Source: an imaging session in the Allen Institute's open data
# Somatostatin cells in visual cortex that answer the second look more than the first

When one picture replaces another, visual cortex is expected to respond most at once and less with every repeat. Seven of the thirteen somatostatin (Sst) interneurons imaged in this patch of primary visual cortex did something else. They gave their largest response one flash late, when the picture came back 750 ms after the change. In two cells that second response was nearly twice the first. Only afterwards did they adapt, and a brief pause in the flashes did not refresh them.

The cells did not all agree. One clearly favoured the first flash. One was suppressed by the flashes and was active in the gaps. Another responded strongly to its favourite picture only when the eye pointed a certain way. In this mouse, Sst activity was far from uniform: it was divided among cells by picture, by moment and by behavioural state.

## The circuit and the experiment

From other work, Sst cells are known to collect excitation from nearby pyramidal cells and return inhibition to their dendrites. The synapses that excite them facilitate, growing stronger with repeated use, so their inhibition arrives with a delay (Stachniak et al., 2023). They also trade inhibition with interneurons that express vasoactive intestinal peptide (VIP), which favour weak stimuli where Sst cells favour strong ones (Millman et al., 2020). Neither pyramidal nor VIP cells were recorded here, so every mechanism offered below is an inference.

Thirteen Sst cells were imaged with the calcium indicator GCaMP6f in a 146-day-old male mouse. They lay 275 µm deep, probably in lower layer 2/3. The mouse had been trained to lick when a repeating picture changed, and had met these eight natural pictures in 15 earlier sessions. On this day the spout was withdrawn and it only watched. For an hour, pictures flashed for 250 ms every 750 ms, typically in series of twelve. There were 355 changes of picture, and 197 flashes were left out. Five minutes of grey screen came before and after, and ten repeats of a short film closed the session. The mouse was moving during only 11% of the flashes.

Eleven cells were driven by the flashes, starting about 70 ms after onset and peaking near 280 ms. The timing is secure, because stray screen light marked each flash in the background at the expected moment. One cell was suppressed. The last gave rare, large bursts and had no overall flash response. A "response" below is the rise in background-corrected fluorescence 160–390 ms after onset, as a percentage of resting brightness. Much of that brightness is background, so ratios mean more than absolute sizes.

## Most cells peak one flash after the change

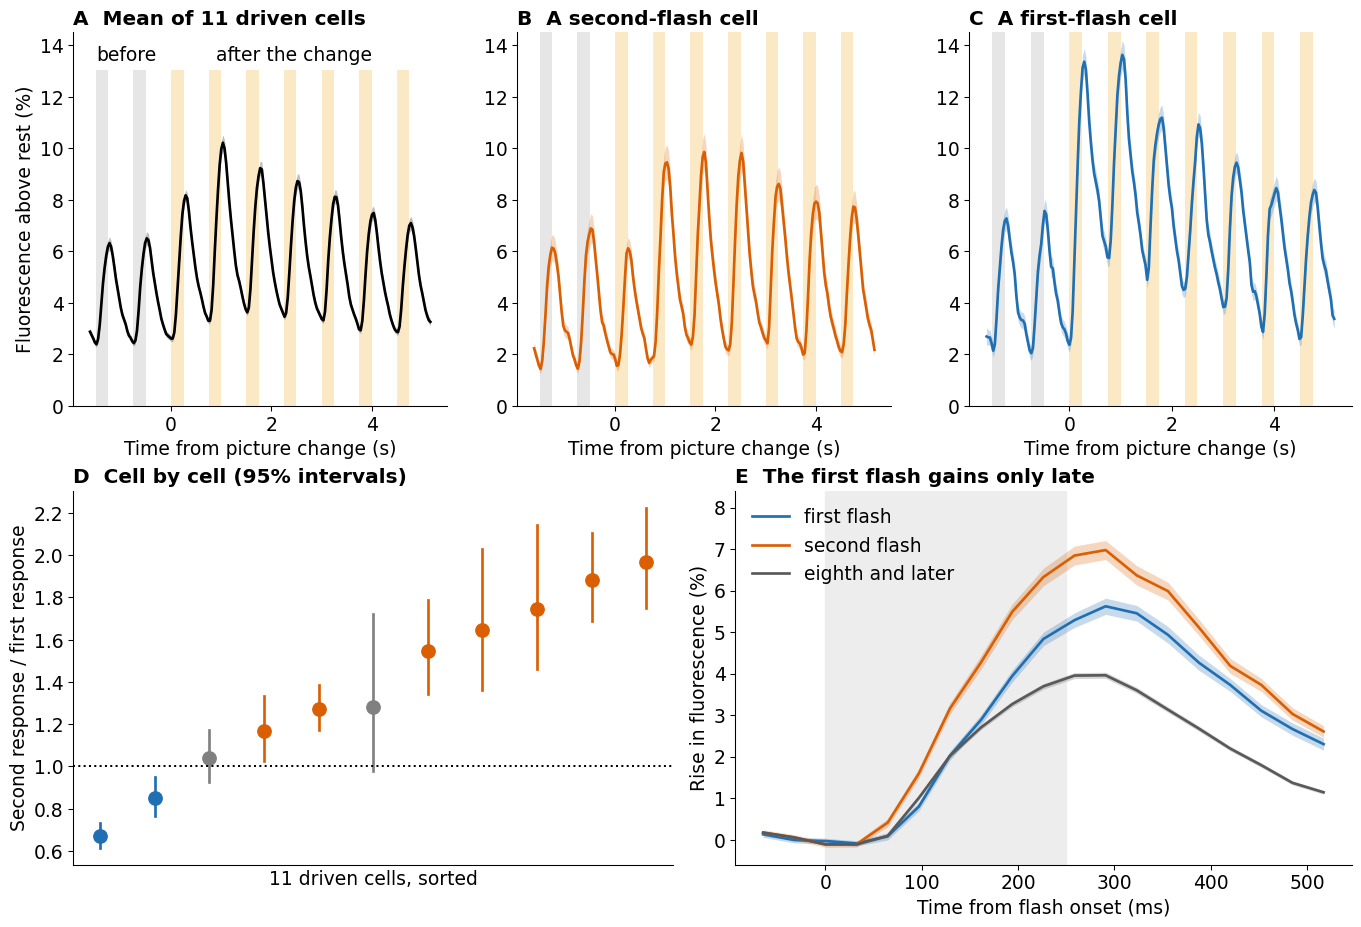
The driven cells responded with 4.7% to the first flash of a changed picture, 5.9% to the second, and 3.4% from the eighth onward (panel A). Over 339 changes, the second response was 1.26 times the first (95% interval 1.20–1.32). At sham changes, where the picture stayed the same, the ratio was 0.98.

Seven of the eleven cells significantly favoured the second flash, by factors of 1.17 to 1.97, and two showed no clear difference (panel D). Two leaned towards the first, with ratios of 0.67 and 0.85, though the weaker preference vanishes once the fading tail of the first response is allowed for. The cell in panel B, alone among the eleven, responded less to the change itself than to a much-repeated picture, then doubled its response. The cell in panel C doubled its response immediately; its second peak looks as tall only because it rides on the first. These habits belonged to the cells: their ratios in the two half hours correlated at 0.88.

The mouse did react to some changes, moving during 17% of second flashes against 9% just before the change. But the second flash was not simply catching a startled mouse. The ratio was 1.22 when the animal was still, and 1.17 when it was still and its pupil did not widen. Leftover calcium, which can make the indicator more sensitive, explains only part of the effect. At equal starting fluorescence, six of the seven cells kept their preference, and the two strongest kept about 90% of it.

One result limits the claim. The neuropil, the surrounding mesh of labelled Sst axons and dendrites, responded equally to the two flashes (ratio 1.01). The effect therefore cannot be contamination from the neuropil. But the wider Sst population may be more evenly divided than these eleven cells.

Facilitating input is one possible explanation. The first flash would prime the synapses from the pyramidal cells that the picture excites, and the second would find them stronger. That requires priming to outlast half a second of grey, which this session cannot test. There is a precedent in the circuit: in layer 4, Sst activity builds over the first seconds of a familiar grating (Hayden et al., 2021). The division among cells has a looser one, on a slower timescale. Over ten seconds of high contrast, 32% of Sst cells sensitize and 68% depress (Heintz et al., 2022).

## The extra response to a change comes late

A shorter delay appears within a single flash (panel E above). Between about 80 and 150 ms, the cells responded no more to a changed picture than to a much-repeated one, 1.4% in both cases. Only afterwards did the responses part, reaching 4.8% against 3.2% between 260 and 450 ms. On the second flash the advantage was there from the start, with an early response of 2.2%. The population reached half its peak at 156 ms on the first flash, 138 ms on the second and 129 ms on late repeats.

The equal early average hides opposite behaviours. In the two strongest second-flash cells, the early response to a change was only 0.28 and 0.53 of that to a late repeat. In the two cells that leaned towards the first flash, it was 1.5 and 1.9 times as large. The neuropil's early response was about a quarter larger for a change, so part of the Sst network registers the change without delay.

Unprimed synapses would need more spikes, and so more time, to bring a cell to threshold. A brief wave of inhibition at the change would look much the same. Either way, a reasonable guess is that pyramidal cells signalling a change have a few tens of milliseconds before inhibition from the slower Sst cells catches up with them.

## The cells adapt within seconds, and a brief pause does not restore them

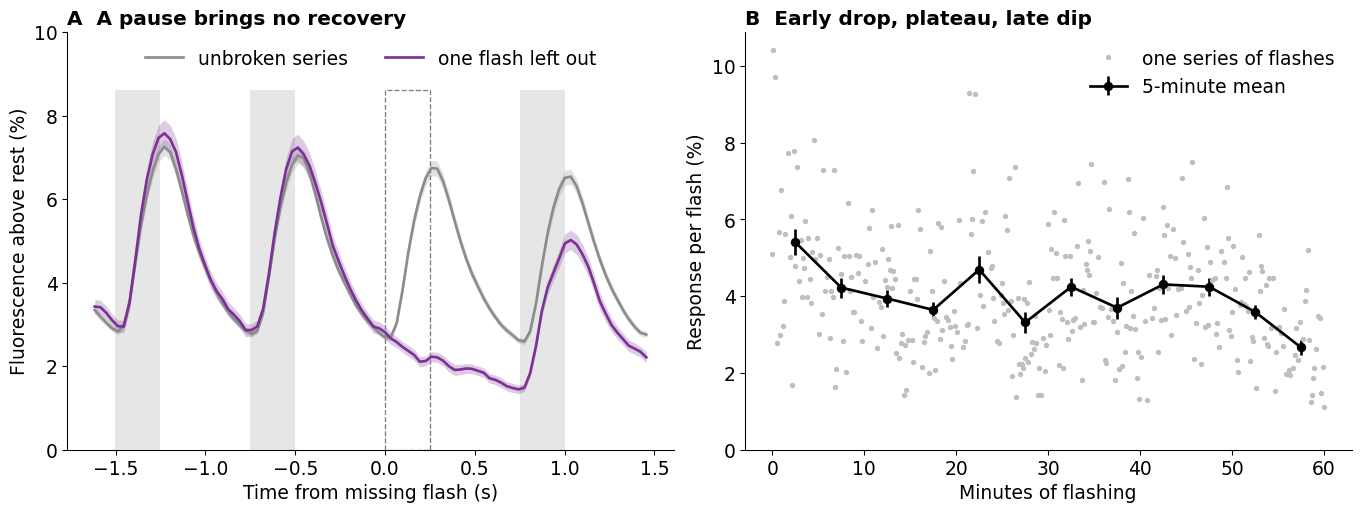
After the second flash the population response decayed with a time constant of about 2 seconds, settling at 59% of its peak. All eleven cells declined, to between 39% and 75% of their second response. This was not general exhaustion, since the next change of picture started the cycle again.

A missing flash lengthened the grey gap from 0.5 to 1.25 seconds. The driven cells did not announce it, and their calcium simply went on falling (panel A). The one exception was a marginal rise of 0.9% in one cell.

If adaptation were a quickly recovering fatigue, the response after this rest should have been larger. Across 145 omissions it was 0.93 of the response at the same point in an unbroken series (interval 0.84–1.03). Allowing for the fading tail of the preceding response, it was 0.82 (0.74–0.90). The absence of recovery is thus firm, while the size of the loss depends on that allowance. No cell gained significantly. With the allowance, the two strongest second-flash cells were among the clearest losers, falling to 0.70 and 0.74.

Two processes could account for this: a priming that fades within about a second, and a picture-specific adaptation that lasts longer. A pause would remove the first and leave the second. VIP cells offer another route. With familiar pictures they ramp up during omissions (Garrett et al., 2020), so their inhibition should be strongest just as the next flash reaches the Sst cells.

## Responses weaken over the hour, for uncertain reasons

The mean response was 5.4% in the first five minutes, held near 4.0% from minute 10 to minute 50, and dipped to 2.7% in the last five (panel B above). From the first quarter hour to the last it fell by 24%, with nine cells weakening and two growing. The advantage of the second flash did not fade, staying between 1.19 and 1.29 in every quarter.

Drowsiness is a poor explanation for the overall fall, because the pupil was 29% wider in the last quarter than in the first. The early drop did coincide with the mouse settling down. Its pupil narrowed, and it moved during 23% of flashes in the first five minutes but only 4% between minutes 10 and 20. About 70% of the drop to the plateau remained after allowing for movement, pupil and gaze. That part may reflect renewed habituation to the flashing, even with pictures this familiar.

The slower changes are less trustworthy. Cells whose resting brightness fell most also lost the most response (correlation 0.69), as expected if the plane of focus crept. The cells were certainly still working at the end. All eleven followed the closing film more reliably than chance, with a median correlation of 0.58 between repeats.

## Each cell has its own pictures and keeps them

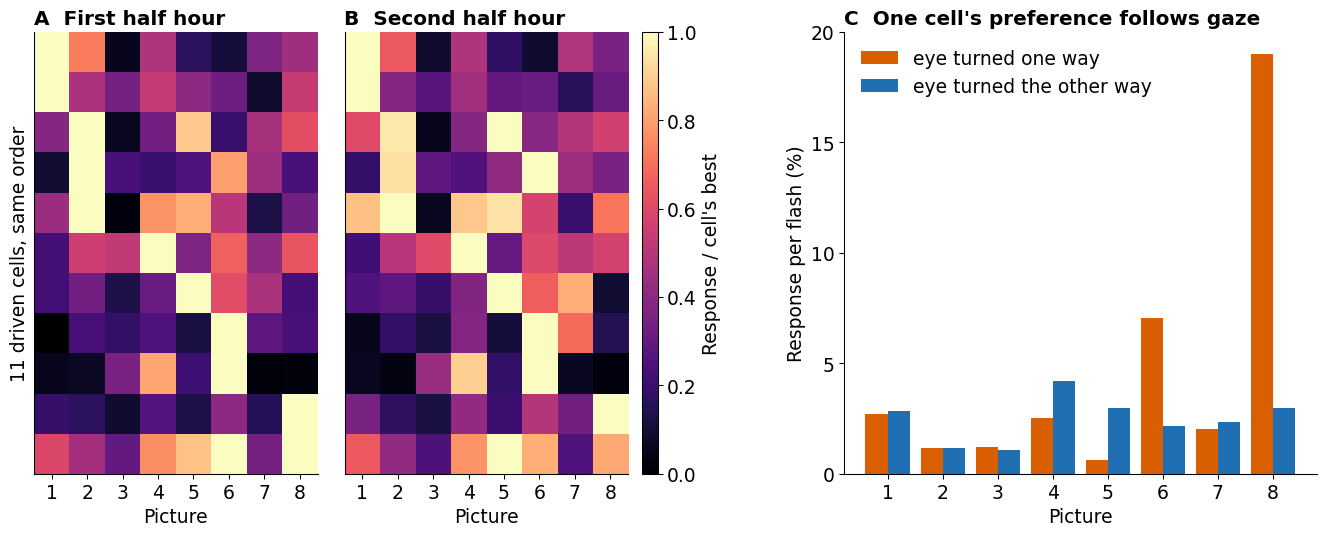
Nearly every picture excited every driven cell a little, in 85 of 88 pairings. Yet the median cell exceeded half its best response for only two of the eight pictures. Six different pictures were some cell's favourite, and two cells' preferences were on average almost unrelated (correlation 0.08). From a single flash, the eleven cells identified the picture 62% of the time in held-out series, where chance is 12.5%.

These preferences outlasted the changes in response size (panels A and B). A cell's profile across the eight pictures correlated between half hours at a median of 0.95, and never below 0.88. Eight cells kept the same favourite, and the other three swapped among close rivals. The pattern from the first quarter hour still identified 51% of flashes in the last, against 57% for that quarter's own pattern.

Some of the variety followed position. Preferences correlated at 0.22 among the closest third of cell pairs, and at −0.03 among the farthest third. Cells in different places look at different parts of a picture, so they could disagree even if each simply pooled the pyramidal cells around it. Each might also weight a particular subset of those cells. Either way, a change of picture changes which Sst cells are active, as well as how active they are.

## A preference can depend on where the eye points

One cell seemed erratic, responding strongly to picture 8 in some series and barely at all in others. The difference followed the eye (panel C above). With the mouse still, the cell gave 19.0% when the eye lay to one side of its median horizontal position, and 3.0% when it lay to the other. The gap appeared in every quarter hour. It was not a general change in excitability, since the response to picture 5 moved the opposite way, from 0.6% to 3.0%.

Gaze and arousal were linked in this mouse, and the full response needed both. With the eye on the favourable side, the cell gave 23% when the pupil was wide but only 6% when it was narrow. With the eye on the other side, it gave about 3% whatever the pupil did.

Weaker effects of gaze were common. In ten of the eleven cells, eye position improved the prediction of held-out responses beyond pupil, movement and time. It added 1 to 9 percentage points of explained variance, mostly near the low end. Picture profiles agreed less between the two eye positions (median correlation 0.79) than between the two half hours (0.95).

The likely cause is that an eye movement slides a different part of the picture over the cell's receptive field, while arousal scales the response to whatever lands there. Receptive fields were not mapped, but the result suggests that some of these Sst cells depend on quite local features. Their apparent unreliability may partly reflect a changing retinal image.

## Movement amplifies the visual response

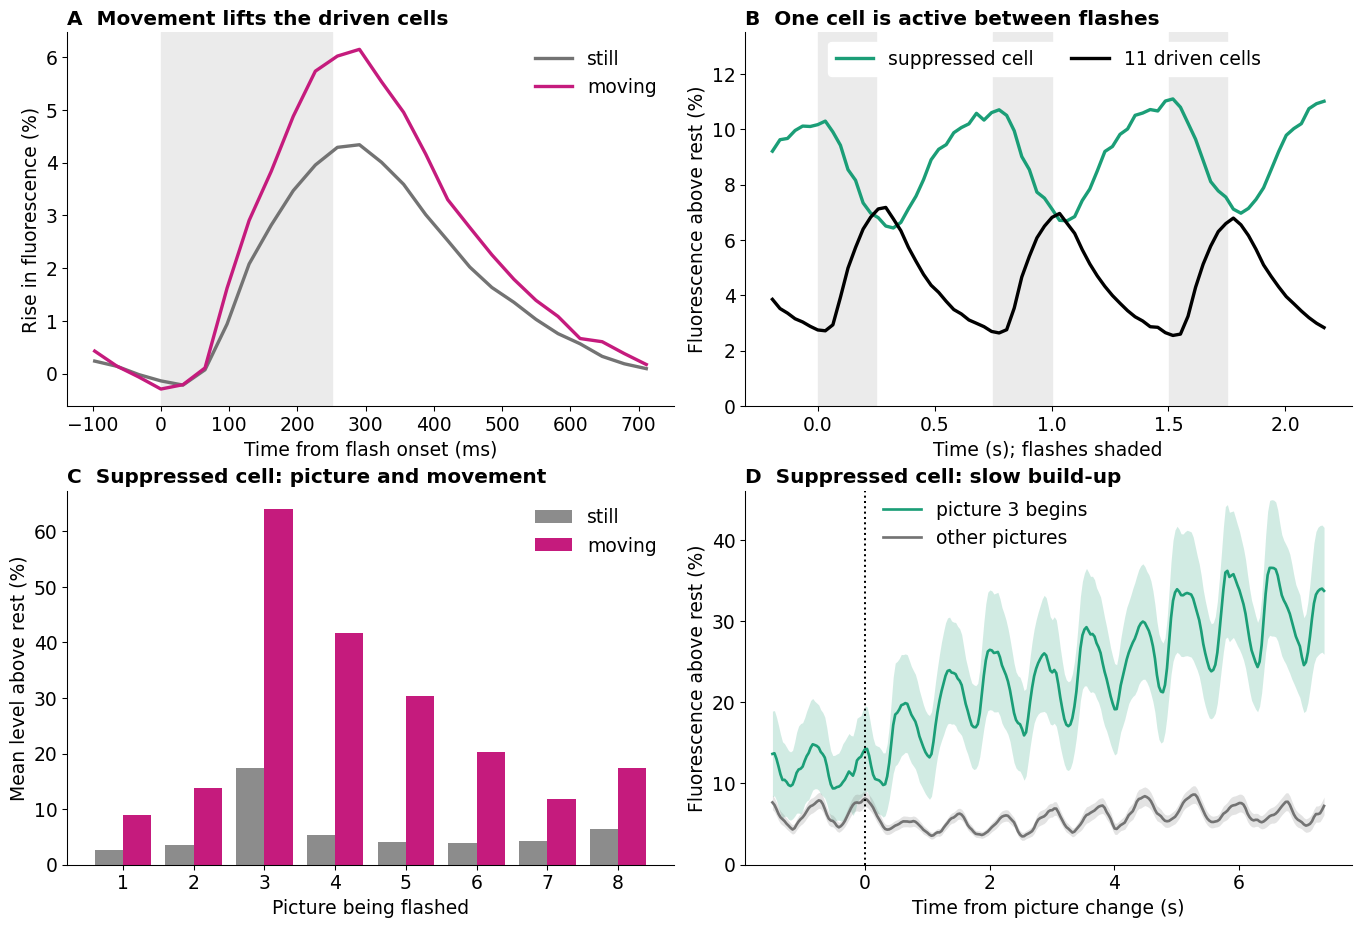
The mouse mostly shuffled, typically for a second or less. Even so, movement raised the driven cells' response 1.42-fold (interval 1.30–1.52) for the same picture at a similar time in the session (panel A). Eight cells gained, by factors of 1.2 to 2.0. Two did not change clearly, and one fell to 0.44 of its still response.

For most cells, movement needed a picture to act on. On the grey screen, it shifted the fluorescence of seven of the eight amplified cells by less than 1%, which also argues against an artefact of brain motion. Seven of the eleven driven cells produced no detectable calcium event at all in ten minutes of grey, though another was busier on the opening grey screen than during the flashes.

This agrees with reports that locomotion strengthens Sst responses during visual stimulation (Pakan et al., 2016; Dipoppa et al., 2018). It goes against the simplest scheme, in which moving excites VIP cells and thereby silences Sst cells. Stronger pyramidal drive probably outweighs that inhibition when a large picture is on the screen. Movement and arousal rose together here and cannot be fully separated; at similar pupil sizes the gain was about 1.3.

## One cell is active in the gaps

The brightest of the thirteen cells ran in antiphase to the driven ones (panel B above). It was active in episodes, and spent half the hour no more than about 2% above rest. On average, each flash pulled it from 10.2% above rest to 6.4% within about 320 ms, and it climbed back during the grey. All eight pictures produced the dip. When a flash was left out the dip vanished, so it was caused by the picture and not by an internal rhythm. It was also present before any background correction.

Two things influenced how active this cell was (panel C). It averaged 28% above rest when the mouse moved and 6% when it was still. It also averaged 24% during series of picture 3, against 3–10% for the other pictures. After a change to picture 3 it built up while its neighbours adapted, its mean level rising from about 12% to 31% over six seconds (panel D). A minority of series carried most of that rise, and the median went from 3% to 11%. During the continuous film it stayed near 3% even when the mouse moved, so tissue motion is an unlikely cause of its activity.

One guess is that this cell is excited by arousal and inhibited by cells that the pictures drive. Picture 3 was indeed the weakest stimulus for the driven Sst cells. Against that, their summed response did not predict its activity across all eight pictures (rank correlation −0.05). Absence of pictures was not enough either: with the mouse still, it averaged 32% in the opening grey period but 4% in the closing one. A response to the disappearance of particular pictures may contribute.

Suppression by familiar pictures and activity between them are known traits of VIP cells (Garrett et al., 2020), although this cell lacked their ramp during omissions. It could be an unusual Sst subtype, or a cell of another class marked by the same genetic label.

## What this suggests about the circuit

In this mouse, a change of picture set off a sequence. A minority of the imaged Sst cells reacted strongly at once. The majority built up more slowly, peaked on the repeat, and then relaxed over a few seconds. The picture and the direction of gaze shaped which cells took part, and movement and arousal scaled their responses. All of this happened with no task to perform and no reward.

A tempting interpretation is that these cells restrain a change less than its first repetition, helping pyramidal responses to fall after the first flash. Thirteen cells in one passive session cannot establish that, and calcium does not measure the inhibition delivered. The idea does make a prediction: silencing such cells should release pyramidal activity more on the second flash than in the early part of the first.

